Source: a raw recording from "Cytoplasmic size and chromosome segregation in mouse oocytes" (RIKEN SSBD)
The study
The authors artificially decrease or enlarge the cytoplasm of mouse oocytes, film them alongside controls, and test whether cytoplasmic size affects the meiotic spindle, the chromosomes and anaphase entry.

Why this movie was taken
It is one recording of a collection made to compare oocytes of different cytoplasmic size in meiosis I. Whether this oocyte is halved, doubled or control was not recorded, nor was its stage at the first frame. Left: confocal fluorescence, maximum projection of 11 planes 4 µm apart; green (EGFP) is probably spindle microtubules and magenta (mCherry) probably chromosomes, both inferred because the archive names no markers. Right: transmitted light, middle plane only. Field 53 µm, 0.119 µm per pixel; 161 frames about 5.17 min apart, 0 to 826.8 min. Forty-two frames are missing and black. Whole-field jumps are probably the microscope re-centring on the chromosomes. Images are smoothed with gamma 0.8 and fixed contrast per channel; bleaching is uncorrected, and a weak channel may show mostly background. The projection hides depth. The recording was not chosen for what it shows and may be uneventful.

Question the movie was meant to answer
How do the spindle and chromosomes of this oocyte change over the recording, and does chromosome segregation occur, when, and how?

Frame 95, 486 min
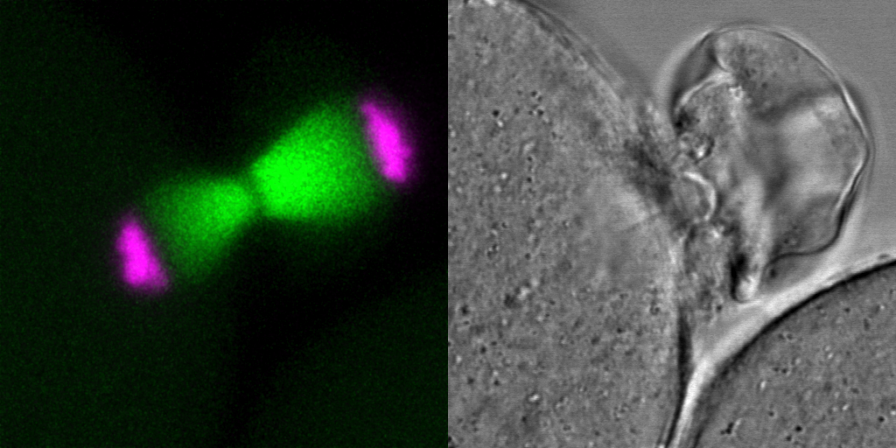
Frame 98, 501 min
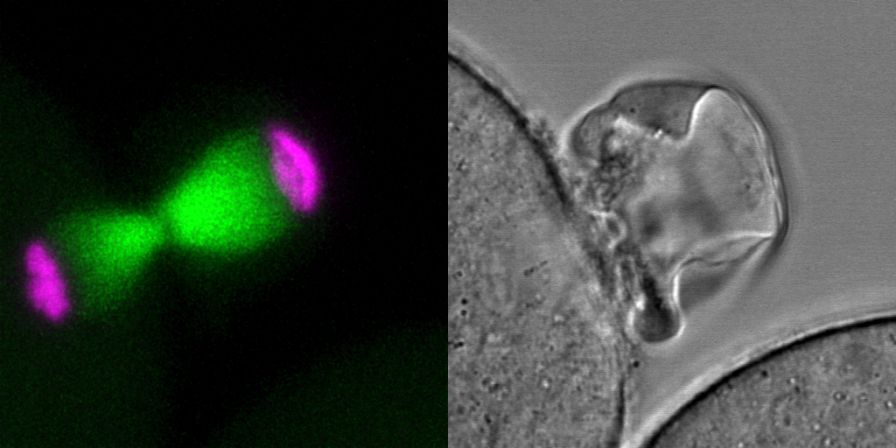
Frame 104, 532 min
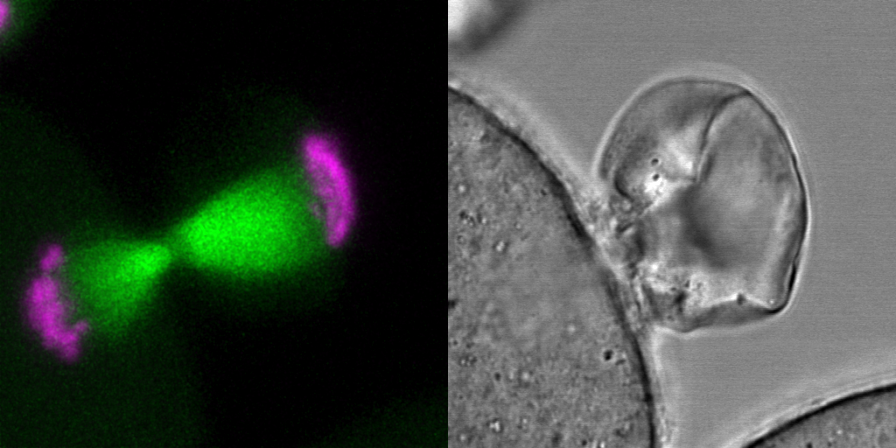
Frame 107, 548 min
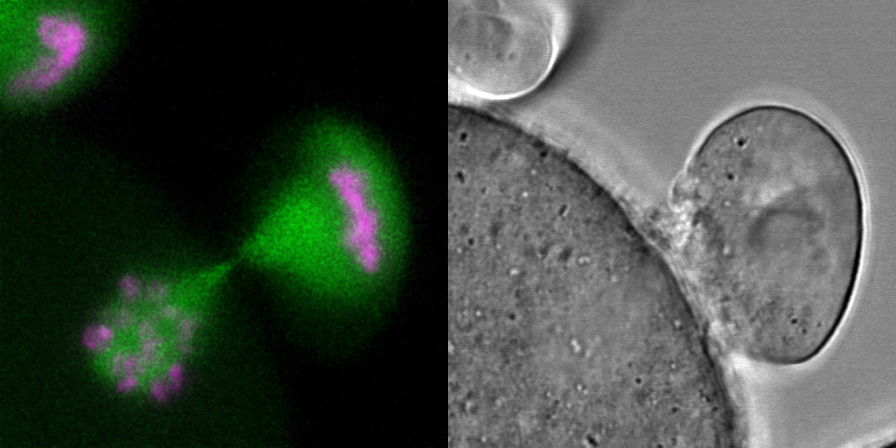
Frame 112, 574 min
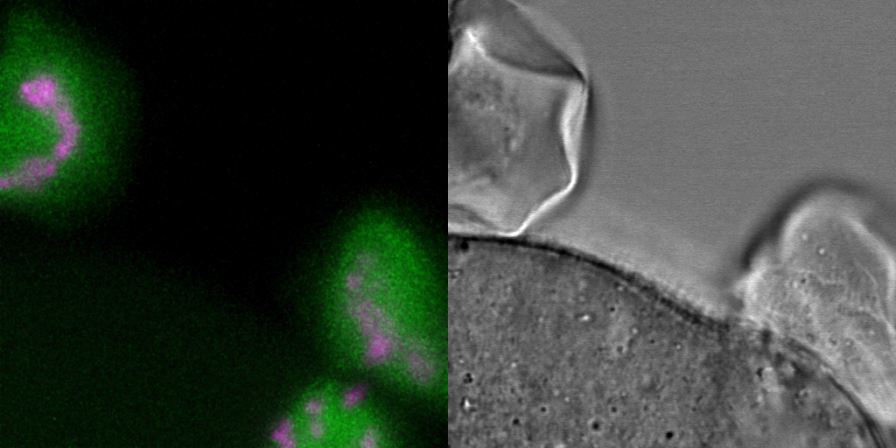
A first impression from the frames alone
Two ends of one still-bridged spindle enter different states: the oocyte restarts meiosis II while the polar body does not. Seen: from 532 to 548 min the oocyte set breaks from a bar into scattered condensed bodies on a new rounded microtubule array. The polar-body set stays one connected plate, its half-spindle only fades, and diffuse marker rises around it. Microtubules still cross the neck at 548 min. By 563 min the oocyte array has grown and the polar-body chromatin is dim and continuous. Inference: Cdk1 reactivation, chromosome individualisation and chromatin-driven nucleation occur only on the oocyte side, before visible microtubule separation. Cytoplasmic volume, supply of cyclin or nucleation factors, or a diffusion barrier at the midbody could decide this, which bears directly on the study's question.

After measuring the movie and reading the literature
Polar body chromosomes often separate later than egg's
In two of three filmed mouse egg-cell divisions the egg's chromosomes spread clearly before those in the small polar body, and in the third they spread almost together; only in that third one did the polar body's chromosomes become fully separate within the frames seen.

The tests needed to explain this difference, a Cdk1 or cyclin readout, exchange across the neck, known size groups and raw 3D stacks, were not available. What follows is order and shape in three divisions.

A mouse oocyte goes straight from meiosis I to meiosis II. In the main movie the oocyte's chromatin spreads from 43 to 142 um2 between frames 101 and 107 and breaks into nine pieces, with summed signal unchanged over 101-109, while the polar body's plate stays in one piece (46 to 68 um2). A thread of microtubules is still visible at 107 and not clear at 108. The observation is real.

Clear oocyte priority holds in 2 of 3 divisions: 105 against 111 in main and 108 against 118 in L5. In L28 both sets pass the same threshold at 107, with at most a one-frame oocyte lead, a black frame in the gap, and the polar body then overtaking. Resolution of the oocyte set before the thread goes is clear only in main, partial in L5 and not shown in L28. L27 does not divide in the frames sampled.

'The polar body does not' is too strong. Fully separate chromosomes appear in 2 of 5 polar bodies, both in L28, the sister one keeping a spindle to the last frame. The main sister plate also loosens after frame 109, though it dims as well. The last third of the main movie follows a different polar body.

Green around the two chromatin sets rises within about 7 min in 3 of 3 divisions. This is fragile: it includes overlap with the old half-spindle, baselines are poor in L5 and L28, and a second measure in main differs by 8 min. In the main polar body the rise may be marker released as the half-spindle dissolves.

Projection of 11 planes 4 um apart could hide separate chromosomes in a plate seen edge-on. It cannot create the oocyte's pieces, but it could exaggerate the polar body's lag. Polar-body damage is another strong rival: main's is crumpled before and after, L5's is thin, L28's is round. A size effect rests on one small oocyte and is a guess.

The nearest paper opened, PMC10654508, already infers that severing follows the metaphase II spindle, and describes a midbody cap that retains new protein in the egg. What remains is a variable lag in polar-body chromosome separation, for which I found no timing in print after a limited search. The source paper was not readable beyond its abstract.

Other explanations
1. This PB never reactivates Cdk1 (first reader). For: main PB still largely joined at 113, L5 PB only partly broken up. Against as a rule: L28, 2 PBs. About 0.35 for the main PB, 0.1 as a rule. Untested.
2. PB damage. For: the main sister PB is crumpled and blebbing at 101 and again at 110-113; L5's is thin; L28's is round and smooth. Against: main PB was smooth and rounded at 107-108 when the difference was present. About 0.45 as a contributor; not separable from size.
3. Edge-on view or projection hides separate PB chromosomes. Planes are 4 um apart and merged. Against: the oocyte bar was also edge-on at 101 and resolved. It cannot be excluded for the PB, because the two plates turn differently. About 0.15.
4. Dimming, bleaching or focus. The oocyte effect is safe (summed red flat); PB loosening after 108 is not. About 0.3 for a contribution to PB loosening.
5. PB green rise is marker redistributed from the dissolving half-spindle: half-spindle 0.81 to 0.37 while distal green rises to about 0.4. About 0.55.

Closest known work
PMC10654508 (opened) is nearest. Same: mouse oocyte telophase I to metaphase II, live and fixed; the midbody arms persist and the text says abscission seems not to take place until after the metaphase II spindle is established; a cap keeps nascent protein out of the PB. So restart before severing is known. Left over: timing of chromosome spreading in PB against oocyte, not found in the passages read.
PMC6168559 (opened): Cdk1 inactivation and protrusion; PB chromosome state not addressed in passages read.
PMC3256179 (opened): near-equal daughters; passages read do not compare their meiosis II entry.
PMC7253481 (opened): meiosis II spindle factors; PB not addressed in passages seen.
PMC4418673 (abstract only): meiosis II follows at once with rapid spindle reassembly.
The ten searches were used up; a planned one on first-polar-body fate was refused, so absence from print is weakly tested.

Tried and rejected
Circle fits for the main oocyte disagree (25-88 um; 117-124 um), so it has no size. L5's 75 um is one frame; L28 fits are 60.6-61.6 um in three frames, but 54 at frame 103.
Neck values for frames 101-102 are mislocated. Fixed-point cytosol samples at the PB sides often fell outside it, so free diffusion is not argued.
L5 tracking failed on wrong seeds and was redone. L5's PB loosening is not monotonic: hull 84 (118), 80 (121), 46 (125), 80 (131), and its summed red falls from about 1700 to 895-1200, which weakens it.
L28 red sum in the PB rises from about 1300 to 2700, so depth or focus changes there.
A whole-window hull half-rise for the main PB (103.9) and for the same PB over a longer window (110.2) disagree, so half-rise is not used for that PB. The 1.5x threshold is a chosen cut and was not varied.

